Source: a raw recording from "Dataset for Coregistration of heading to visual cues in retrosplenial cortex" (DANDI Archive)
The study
The authors image calcium activity through a cranial window in retrosplenial cortex of awake head-fixed mice, in local neurons or incoming axons, to ask how this region relates the sense of heading to visual landmarks. A motor turns an air-floated circular chamber around the mouse, which walks along with the floor while its head stays still.

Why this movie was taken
It is one of many recordings, not chosen for what it shows, and may be uneventful. Male mouse SKKS092; the chamber has identical cues on opposite walls; whether the lights were on is not recorded. Single two-photon fluorescence panel of axons and boutons from the anterodorsal thalamic nucleus, virally labelled with GCaMP (6s in the file, 7b in the paper), brighter when an axon is active. 180 frames, 0.3 s apart, 0 to 53.7 s; 1.82 µm per pixel, field about 690 µm. Chamber still 0 to 3.8 s, then turning at about 20 degrees/s to the end; back at the starting heading at 22.3 and 40.5 s. Excerpt of a longer recording: 3 raw frames averaged per frame, 2x2 binning, light smoothing, fixed contrast, no motion or bleaching correction; may be rotated or mirrored.

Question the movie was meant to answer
Does the fluorescence of these axons change as the chamber turns, and if so where, when, and in any relation to heading?

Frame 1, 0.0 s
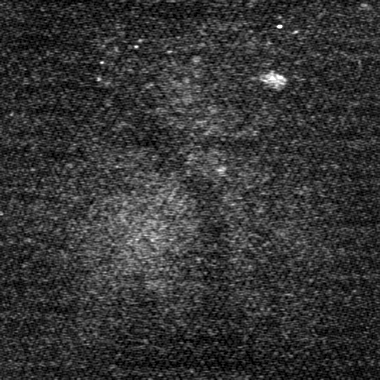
Thalamic axons from the anterodorsal nucleus are being filmed where they arborise and form boutons among retrosplenial neurons, whose own cell bodies carry no label here. In other work, about half of mouse anterodorsal neurons are head-direction cells, each firing most when the animal faces its preferred direction, and they drive retrosplenial cortex strongly (PMC10932540). The signal normally depends on vestibular and self-motion input through the mammillary nuclei and is anchored by visual landmarks. Here the head never turns, so the semicircular canals report no rotation; only the moving walls, if lit, and the mouse's steps can update heading. Spikes invading an axon open calcium channels, and GCaMP brightens, then fades more slowly than the firing. If heading is tracked, rotation should move activity from one set of axons to another; identical opposite cues test whether the input follows heading or is drawn to the ambiguous landmarks.

The chamber is still, so a tuned population should hold a steady subset active. The axons give a dim, diffuse haze, strongest in a broad central patch, probably many fine, unresolved fibres at resting calcium. The darker band beside it is probably a vessel's shadow. One compact patch, some 45 µm long, and a few sharp puncta stand out. The patch is far larger than a bouton, so it could be a dense axon cluster or a brightly labelled or autofluorescent body. One frame cannot separate activity from expression or autofluorescence; change during turning can.

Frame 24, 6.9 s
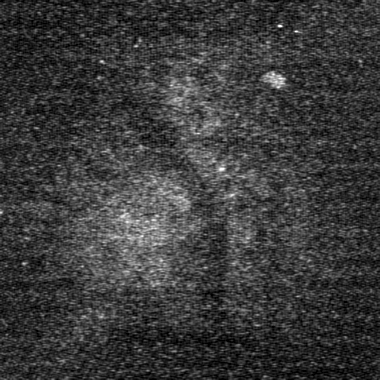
The axon field's calcium signal steps up within about 1.2 s of the chamber starting to turn, the clearest link to rotation so far. While the chamber was still the haze faded steadily, losing about a quarter of its brightness above the dark surroundings; between 4.2 and 5.1 s it then rises by about half, in the central patch, the strip of neuropil across the dark band and beyond. The heading has moved only about 20 degrees by then, so a shared signal such as arousal, walking or visual motion fits better than each axon reaching its own preferred direction. The compact patch dims briefly at 5.1 s but is back to normal by 6.0 s while the haze stays high, so focus alone cannot explain the step.

A further rise begins at 6.9 s, near 60 degrees, and this one is ambiguous: the compact patch and nearby puncta dim together while the band's edges sharpen, so the brain probably shifts in depth, perhaps as the mouse walks. The bright spot beside the band fades from about 1.8 to 2.4 s, with the compact patch and distant puncta steady, then recovers after 4.5 s. Falling and rising calcium fits that better than lost focus. A repeat at the same heading next turn would favour tuning.

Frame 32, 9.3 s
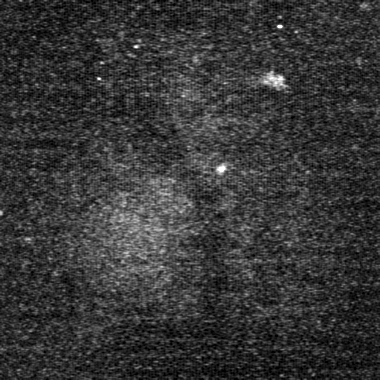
The axon field's diffuse calcium signal peaks near 7.5 s and falls back as the chamber passes from about 70 to 105 degrees. The haze stays bright to about 7.8 s, then declines, most clearly in the strip across the dark band; the broad central patch remains brightest. It does not return to the level seen before turning. One explanation is that axons tuned to the earlier headings are falling silent while GCaMP decays; another is waning arousal or walking. The compact patch brightens again as the haze falls and several distant puncta sharpen, so brain movement through the focal plane probably contributes and heading tuning remains unproven.

The bright spot beside the band instead jumps in brightness at 7.5 s and stays bright. The jump coincides with a shift in depth, but the spot holds its level after the compact patch and puncta recover from about 8.1 s, so a sustained calcium rise is likely, as in a local input entering its preferred range. At about 13–16 µm across, it is too large for a single bouton; it may be a bouton cluster or another bright body.

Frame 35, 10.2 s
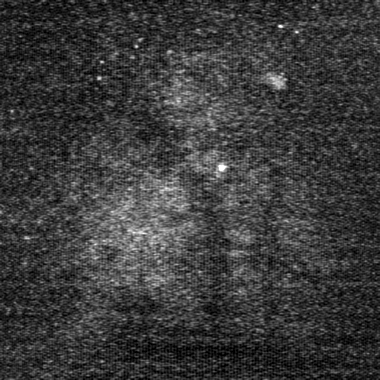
The axon field brightens again as the chamber turns from about 110 to 125 degrees, in much the same neuropil that had dimmed before 9.3 s. The haze builds over 0.9 s in the central patch, the strip across the dark band and the tissue alongside it. This rapid recovery weakens the earlier idea that axons tuned to the first headings had simply fallen silent. Axons with different preferred headings may intermingle here, or arousal and walking may drive many axons together.

The compact patch meanwhile shrinks and dims, mostly after 9.6 s, and the band's edges sharpen. The same combination appeared at 6.9 s, so brain movement in depth probably contributes again. The two haze rises are only about 65 degrees apart, so the 180-degree symmetry of the cues does not explain them. The bright spot stays bright while the patch fades, so the two do not share one signal; this fits sustained calcium or a stable bright body in focus.

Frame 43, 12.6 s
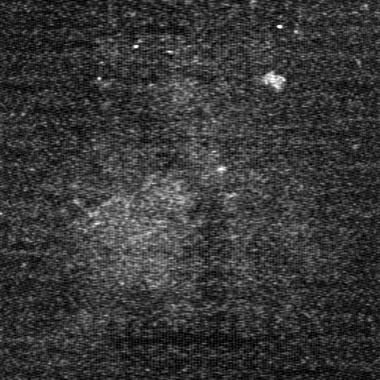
A short stretch of thalamic axon, probably with branches, fires as the chamber turns through about 140 to 175 degrees. This is the first resolved axonal event in the movie. At the edge of the central patch, beaded strands about 90–100 µm long emerge from the haze at 11.1 s, peak at 11.7 s near 150 degrees and have lost roughly half their brightness by 12.6 s, when they are still faintly visible. The strands brighten together, so they are probably branches of one axon or axons sharing input, and the beads are probably boutons filling with calcium.

Movement in depth does not explain this. Focus had already returned at 10.8 s, when the compact patch recovered but no strands showed, and the patch then stays bright while the strands rise and fade. The quick rise and slower fall are what a GCaMP transient should look like. Heading tuning would predict a repeat near 30 and 48 s; a response to the matching opposite wall would add one near 21 s.

The diffuse signal reaches a peak at 10.5 s and drops sharply in the next frame as the compact patch recovers, so much of that drop is refocusing; it then declines slowly. The bright spot dims from 10.5 to 11.4 s, from falling calcium or the same shift in focus.

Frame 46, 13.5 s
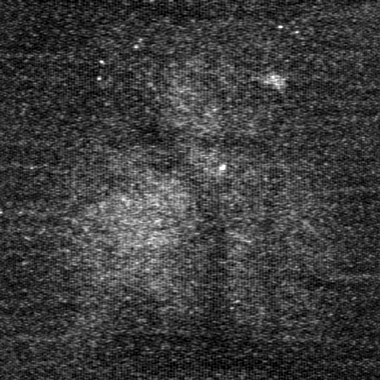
The axon field brightens again, as the chamber turns from about 180 to 190 degrees and the mouse faces opposite its starting heading. The diffuse signal is flat from 12.6 to 13.2 s, then jumps in a single 0.3 s frame at 13.5 s, in the central patch, the strip across the dark band and the tissue beyond. The compact patch and distant puncta dim in that same frame, so a shift in depth probably produces much of the jump. A calcium contribution remains possible: axons preferring this direction may be firing, or the matching wall may be recruiting them. But successive peaks during the turn have come about 3 s, or 60 degrees, apart, which fits neither one preferred heading nor the 180-degree cue symmetry. Bouts of walking or arousal, or mixed tuning, could explain them.

The bright spot tightens and strengthens by 13.2 s, through rising calcium or regained focus. The beaded strands have dwindled to a trace through 12.9–13.5 s, continuing a decay that began before the focus changed, as expected of a finished transient.

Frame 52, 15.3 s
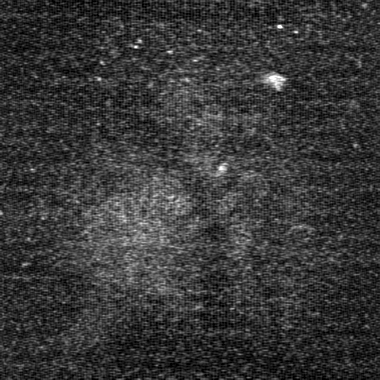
The thalamic axon field's diffuse calcium signal falls for a third time during the turn, as the chamber goes from about 190 to 225 degrees past its starting heading. The haze stays bright until about 14.1 s, then fades over roughly a second, first in the strip across the dark band and by 15.3 s in the central patch too. This gradual loss would suit GCaMP decaying as many axons fire less, through heading tuning or waning walking or arousal.

The compact patch brightens and sharpens from about 14.4 s and some distant puncta change, so the recurring opposition between patch and haze continues, and a shift in depth probably contributes. The beaded strands do not reappear although the patch is bright again, which modestly supports their having been a calcium transient. The bright spot weakens around 14.4 s but persists, becoming less compact by 15.3 s; that looks more like changing focus than clean silencing of an input.

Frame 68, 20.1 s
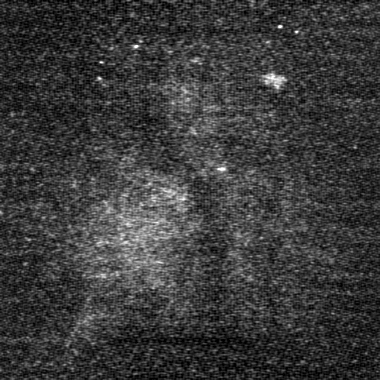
The thalamic axon field stays fairly quiet through roughly 225 to 300 degrees of the turn, then its diffuse calcium signal rises by 20.1 s, near 315 degrees. From 15.3 to 19.2 s the haze varies only modestly, so the earlier spacing of about 3 s between rises skips a beat. Continuous rotation alone therefore does not drive the signal. This rise builds over about a second, is strongest in the central patch, especially its margin next to the dark band, and is weaker in the strip across the band that led earlier rises. A different mix of axons may be firing, as heading tuning would predict, but uneven walking or arousal fits too.

Unlike the previous rises, this one comes with little sign of movement: the compact patch and the distant puncta hold nearly steady as the haze brightens. It is therefore the clearest rise in calcium since turning began. A faint, thin line about 90 µm long appears beyond the central patch between 19.8 and 20.1 s; with focus stable, it is probably an axon becoming active. The next turn can test whether both return near 38.6 s.

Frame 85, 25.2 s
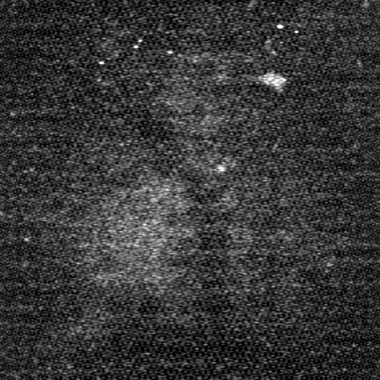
The thalamic axon field stays active as the chamber completes its first turn, in two peaks, then its diffuse calcium signal eases by 25.2 s, about 60 degrees into the second. The haze crests near 20.4 s with focus steady, eases by 22.5 s, and peaks again just as high at 24.3 s, near 40 degrees. The compact patch and puncta dim at 24.0–24.3 s, so movement in depth inflates that second peak. At 6.9 s, the same heading as 25.2 s, the central patch and strip were rising; now both are falling. That weakens stable heading tuning of the pooled signal, though individual axons could still be tuned.

Several resolved axons take turns. The line beyond the central patch and strands inside it glow through about 21.3 s and fade. An oblique segment near the compact patch and a small bead by the central patch light up together from 22.5 to about 24.6 s, starting while focus is stable, so they are probably one axon or axons sharing input. A strand at the central patch's lower margin is active near 20.7 s and again at 24.0–24.6 s. The beaded strands stay silent around 21 s, when the mouse faces opposite their earlier heading, so they show no response to the matching wall on this pass. The bright spot dims around 22.8–23.7 s and returns at 24.3 s, through calcium or focus.

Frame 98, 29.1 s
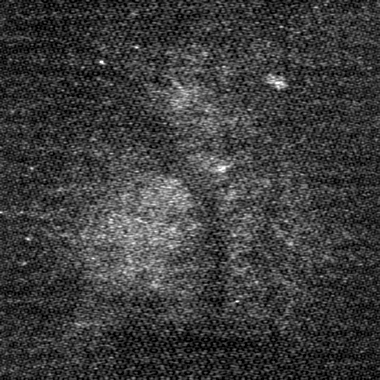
The thalamic axon field stays quiet from about 60 to 110 degrees of the second turn, then brightens quickly by 29.1 s, near 135 degrees. The rise starts after 27.9 s and reaches the central patch, the strip across the dark band and the tissue on its far side. This is close to the heading of the 10.2 s rise, the first approximate repeat across turns, so axons preferring this direction may contribute. The rise at 60 degrees did not repeat, however, and walking or arousal could coincide by chance; a rise near 47 s would strengthen the case.

The same confound also returns: between 28.5 and 29.1 s the compact patch shrinks, several distant puncta vanish and the band's edges sharpen. The brain probably moved in depth again, so some of the rise may be focus rather than calcium. The bright spot fades and changes outline by 27.9 s, then recovers with the haze, which cannot separate the two. The beaded strands have not reappeared, but their predicted time is still about a second away.

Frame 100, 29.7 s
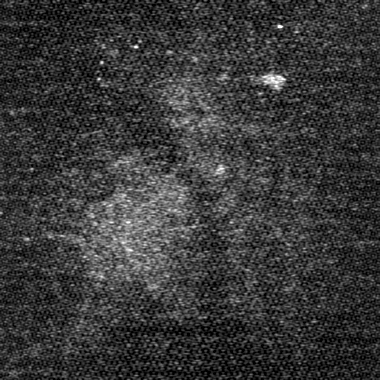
The thalamic axon field's diffuse calcium signal begins to fall as the chamber turns from about 135 to 145 degrees, so the rise that peaked near 29.1 s was brief. The loss is clearest in the strip across the dark band and the tissue on its far side, while the central patch dims less. GCaMP usually decays slowly, so a partial drop within 0.6 s probably combines falling activity with brain movement: the compact patch enlarges and brightens, and distant puncta appear or sharpen.

The first turn followed a similar course here: haze fell, the compact patch brightened and the bright spot weakened near 140 degrees. That could be a heading-locked input, but posture or chamber motion repeating at this angle could shift the brain and mimic tuning.

A thin strand, roughly 60 µm long, shows at the central patch's outer margin, near the predicted time. It may be an active axon, but it is faint and I cannot match it to the earlier beaded strands.

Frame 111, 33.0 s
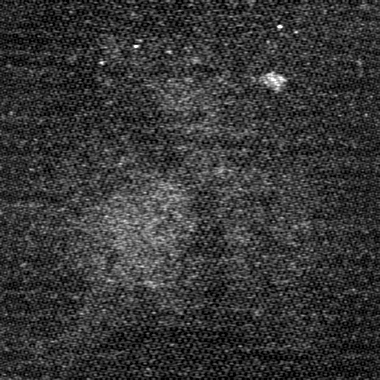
The beaded axon strands fire again at nearly the same heading as in the first turn, the strongest evidence so far for heading-related input. They begin to brighten at 29.7 s, hold a plateau from 30.0 to 30.9 s, near 155–175 degrees, and fade to baseline by about 32.7 s. The two peaks fall within roughly 10–15 degrees of each other, and the same branched pattern of about 90–100 µm returns, so this is very probably the same axon. The thin strand at 29.7 s, lying elsewhere, was a different structure.

The compact patch and puncta stay steady throughout, so a focus shift does not explain the strands' rise or loss; changing calcium fits. The strands were silent when the mouse faced the opposite, matching wall between these firings, which favours heading over the ambiguous cue. Two passes cannot exclude coincidence; firing near 48 s but not 39 s would strengthen the case.

The oblique segment near the compact patch and the bead by the central patch also light up again, at about 30–32.4 s. They last fired at 10–45 degrees, so these axons do not keep to one heading. The pooled haze behaves differently from either: only a small bump marks the earlier rise near 190 degrees, and the strip across the dark band is dim by 33.0 s. The bright spot also weakens, from lower calcium or lost focus.

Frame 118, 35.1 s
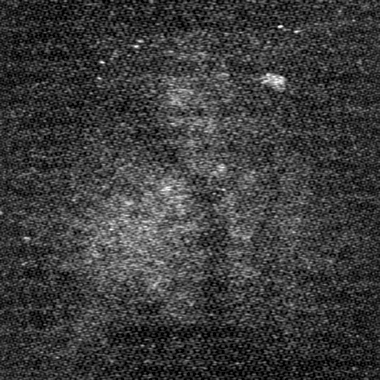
The thalamic axon field's diffuse calcium signal recovers as the chamber turns from about 230 to 255 degrees of the second turn. The haze stays low until about 34.2 s, then builds over roughly a second; by 35.1 s the strip across the dark band, the central patch's near margin and the tissue alongside the band are all brighter. At this heading in the first turn (about 17 s) the field was fairly quiet, so this is another mismatch between turns. It favours arousal or walking over stable tuning of the pooled signal, which probably mixes axons with many preferred directions.

The compact patch dims only slightly during this rise and most distant puncta persist, so a focus shift explains it less well than earlier ones, although the band's edges do sharpen. The bright spot nearly disappears at 34.5 s and is compact again by 35.1 s; such rapid loss and return suggests brain movement more than calcium. The beaded strands remain undetected.

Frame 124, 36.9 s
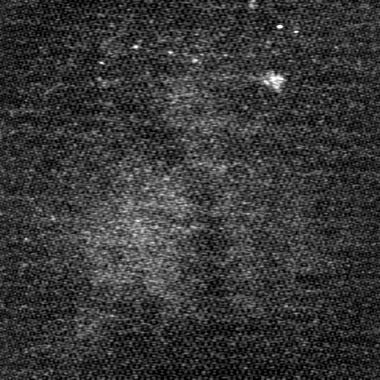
The thalamic axon field's diffuse calcium signal keeps rising until about 36.0 s, near 270 degrees of the second turn, then declines over the next second. The central patch, the strip across the dark band and the tissue beyond it all brighten. The field was fairly quiet at these headings in the first turn, so the mismatch between turns persists and walking or arousal remains at least as likely as tuning.

The haze is already strong at 35.4–35.7 s while the compact patch stays bright, which supports a real calcium component. At 36.0 s, however, the patch and several distant puncta dim together within one 0.3 s frame. The patch largely recovers by 36.6 s, and additional puncta and a bright body at the field's edge appear by 36.9 s. GCaMP rarely decays that fast, so brain movement in depth probably explains this dip and exaggerates the haze's peak and fall. The bright spot nearly vanishes at 36.9 s, again probably from lost focus.

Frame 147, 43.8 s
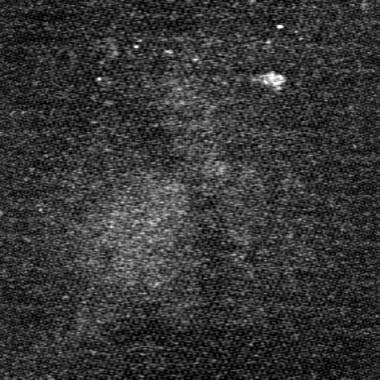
Several thalamic axons become active as the second turn nears completion, while the pooled signal stays low. Short, beaded strands at the central patch's outer margin build from about 37 s, are brightest at 38.1 s near 315 degrees, and fade by about 40.5 s. A strand in the tissue beyond the patch brightens with them, running roughly parallel to the line seen at 20.1 s but about 15 µm from it, so it is probably a neighbouring fibre. A kinked segment, about 40 µm long, shows inside the patch at 37.8–38.4 s. The compact patch stays bright throughout, which favours calcium transients.

These are not the axons that were active at this heading one turn earlier: the lines and inner strands of 20–21 s do not return. The beaded strands that fired near 150–175 degrees also stay silent through 38.6–39.9 s, their second pass facing the matching wall, so their firing was not repeated by the opposite cue.

The diffuse signal does not make the rise predicted near 315 degrees. The haze is only moderate from 37 to 40 s, far below its 20.4 s level, and stays low through 43.8 s, with a small bump near 43 s. No rise matches that at 24.3 s or 6.9 s, so the pooled signal again fails to repeat with heading.

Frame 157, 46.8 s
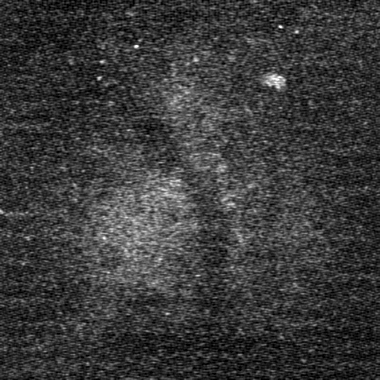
The thalamic axon field's diffuse calcium signal rises again near 125 degrees, as predicted, making this the third turn with a rise at about this heading. From 65 to 110 degrees the field stays fairly quiet, as in the second turn. Between 46.2 and 46.8 s the haze then brightens in the central patch, the strip across the dark band and the tissue along the band's far side. Axons preferring this direction may contribute; chance walking or arousal is now less likely but remains possible, because rises are frequent.

The recurrence does not isolate calcium, however. As on both earlier passes, the compact patch shrinks and dims while the band's edges sharpen, and some distant puncta fade as others appear. Posture or chamber motion at this angle may repeatedly shift the brain in depth, producing a heading-locked change without tuned firing. The bright spot, diffuse around 44.7 s, is more distinct by 46.8 s, which fits either refocusing or calcium. The beaded strands are not evident; their predicted time is still ahead.

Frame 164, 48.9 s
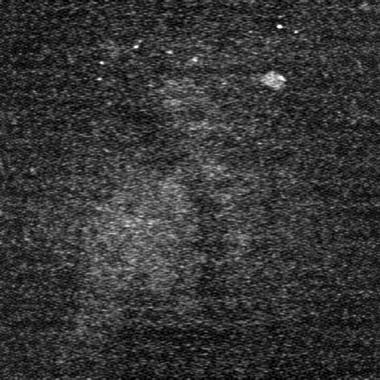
The thalamic axon field's diffuse calcium signal peaks at 47.1 s, then declines gradually as the chamber turns from about 130 to 165 degrees. The central patch, the strip across the dark band and the tissue beyond it all dim. Haze fell over similar headings on both earlier turns, so a loosely heading-locked fall now has three passes behind it. The decline over about 1.5 s suits GCaMP decaying as firing drops, but the compact patch recovers and distant puncta return, so repeated brain movement in depth remains an alternative.

The beaded strands do not return at their predicted time near 48 s. The compact patch and puncta are bright by then, so lost focus is unlikely; these axons more probably did not fire. This weakens the heading-tuning case. A different axon is active instead: a beaded strand of some 60–70 µm lights up within the patch's outer part at 47.1–48.3 s, crossing the old site with a different course. A fainter strand at the patch's outer side, in the same place as the one at 29.7 s, shows at about 47.4–48.6 s, a repeat near 145 degrees on two turns. The bright spot is compact only near 47.1 s, then becomes diffuse, probably by defocus.

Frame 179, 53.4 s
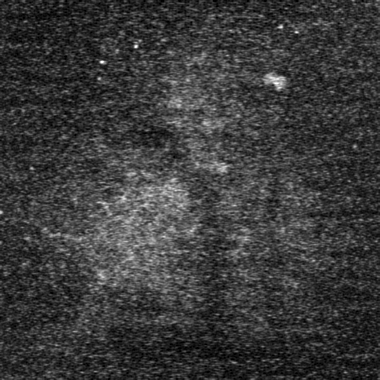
A thalamic axon outside the central patch becomes active near 245 degrees of the third turn, and the wider field then brightens. The diffuse signal changes little from about 165 to 235 degrees. A thin strand some 65–80 µm long appears abruptly at the patch's outer side at 52.8 s, while the compact patch and puncta are still unchanged, so a calcium transient is the better reading. It remains somewhat fainter at 53.4 s. It occupies the same place as the strand seen at 29.7 s and faintly at 47.4–48.6 s, so it is probably the same axon, now brighter and firing about 100 degrees away from those headings. That argues against one narrow preferred direction for it.

By 53.4 s, near 255 degrees, the haze rises in the central patch, the strip across the dark band and beyond it. The second turn rose here too, at 35.1 s, but the first did not. The compact patch shrinks, puncta fade and the band's edges sharpen, so movement in depth probably contributes. The beaded strands stay undetected through their expected headings, leaving two firings in three passes: suggestive, but not proof, of heading tuning.

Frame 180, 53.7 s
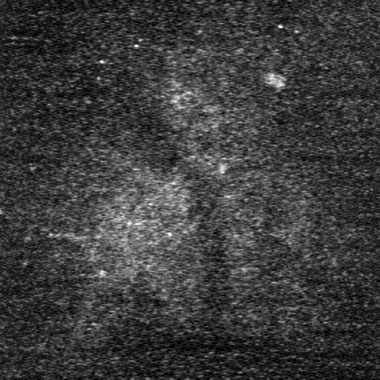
The thalamic axon field's diffuse calcium signal is still climbing as the chamber reaches about 260 degrees of the third turn: over this last 0.3 s the strip across the dark band brightens clearly and the central patch slightly. The strand at the central patch's outer side persists, so its axon probably still holds raised calcium. Within one frame the bright spot tightens, small puncta emerge in the central patch, and a faint ring, some 45 µm across, appears in neuropil beyond the dark band. The ring could be axons around an unlabelled cell or small vessel, or chance noise. The compact patch stays as dim as in the frame before, so the tissue is still displaced in depth and these abrupt local changes need not be newly firing boutons.

Overall, axon fluorescence rises when turning starts and varies during rotation. The rise near 125–135 degrees recurred on all three turns, but with signs of movement each time, and the rest of the pooled signal did not repeat. The beaded strands fired on two of three passes and never when facing the matching wall. Heading tuning is plausible for them but unproven.

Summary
Anterodorsal thalamic axons carry a signal into retrosplenial cortex that, in other work, encodes heading: different axons fire at different directions (PMC10932540), and GCaMP reports the resulting calcium entry. Here most axons form an unresolved haze, which faded while the chamber was still, stepped up by about half above the dark surroundings within about 1.2 s of turning onset, then rose and fell irregularly. Later peaks came near 7.5, 10.5, 13.8, 20.4, 24.3, 29.1, 36.0 and 47.1 s, with another building at 53.4 s. The haze stayed moderate to low from 37 to 46 s. A few resolved axons became active briefly: beaded strands from 11.1 s and again from 29.7 s, lines and inner strands at 20–21 s, an oblique segment and bead at 22.5–24.6 and 30–32.4 s, marginal strands at 37–40 s, an inner strand at 47.1–48.3 s, and an outer strand at 29.7 s, faintly at 47.4 s and strongly from 52.8 s.

The tissue also shifted briefly. At 10.5, 13.8, 24.3, 29.1, 36.0 and 53.4 s the compact patch and distant puncta dimmed together as the haze brightened, with almost no sideways drift. Brain movement in depth therefore probably inflates many peaks, but not the step at turning onset or the 20.4 s rise, when these landmarks held steady or quickly recovered.

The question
Partly answered. Axon fluorescence does change with turning, most clearly as a field-wide step at onset, in the central patch, the strip across the dark band and tissue beside it. The step came too early and too widely for heading tuning alone. The haze then rose near 125–135 degrees on all three turns (10.5, 29.1, 47.1 s), each time with signs of movement; otherwise its course did not repeat reliably from turn to turn. The beaded strands fired near 150–175 degrees at 11.7 and 30.3 s with focus steady, the best evidence for heading, but stayed silent near 48 s although the tissue was in focus. They were also silent on both passes facing the opposite identical wall (about 21 and 39 s), so these axons show no response to the matching cue. Other axons fired once, or at more than one heading.

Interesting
1. The same beaded strands, about 90–100 µm long, brightened and faded together on two turns. They could be branches of one heading-tuned axon filling its boutons. Confident of a calcium transient, unsure of tuning, because the third pass failed. Because the head is fixed, no vestibular turn signal supports heading, and in rats anterodorsal cells can keep firing while losing direction specificity under disorienting rotation (PMC9770022); whether that happens here is a guess. Test with traces over many turns, and with distinct cues or darkness.

2. The haze rose at turning onset before most headings had been visited. Arousal, walking or visual motion may drive many axons together. Confident of the rise, unsure of its cause; it is one onset. Test with repeated starts and stops, movement tracking, pupil recording and darkness.

3. Haze brightness and the compact patch often change oppositely. Posture, walking or vessel dilation may shift the brain and mimic tuning. Fairly sure movement occurs, unsure of its cause. The compact patch, some 45 µm long, persists throughout and its changes track focus, so it may be an autofluorescent or heavily labelled body. Test with a calcium-insensitive second fluorophore and volume imaging, plus emission spectra and histology for the patch.

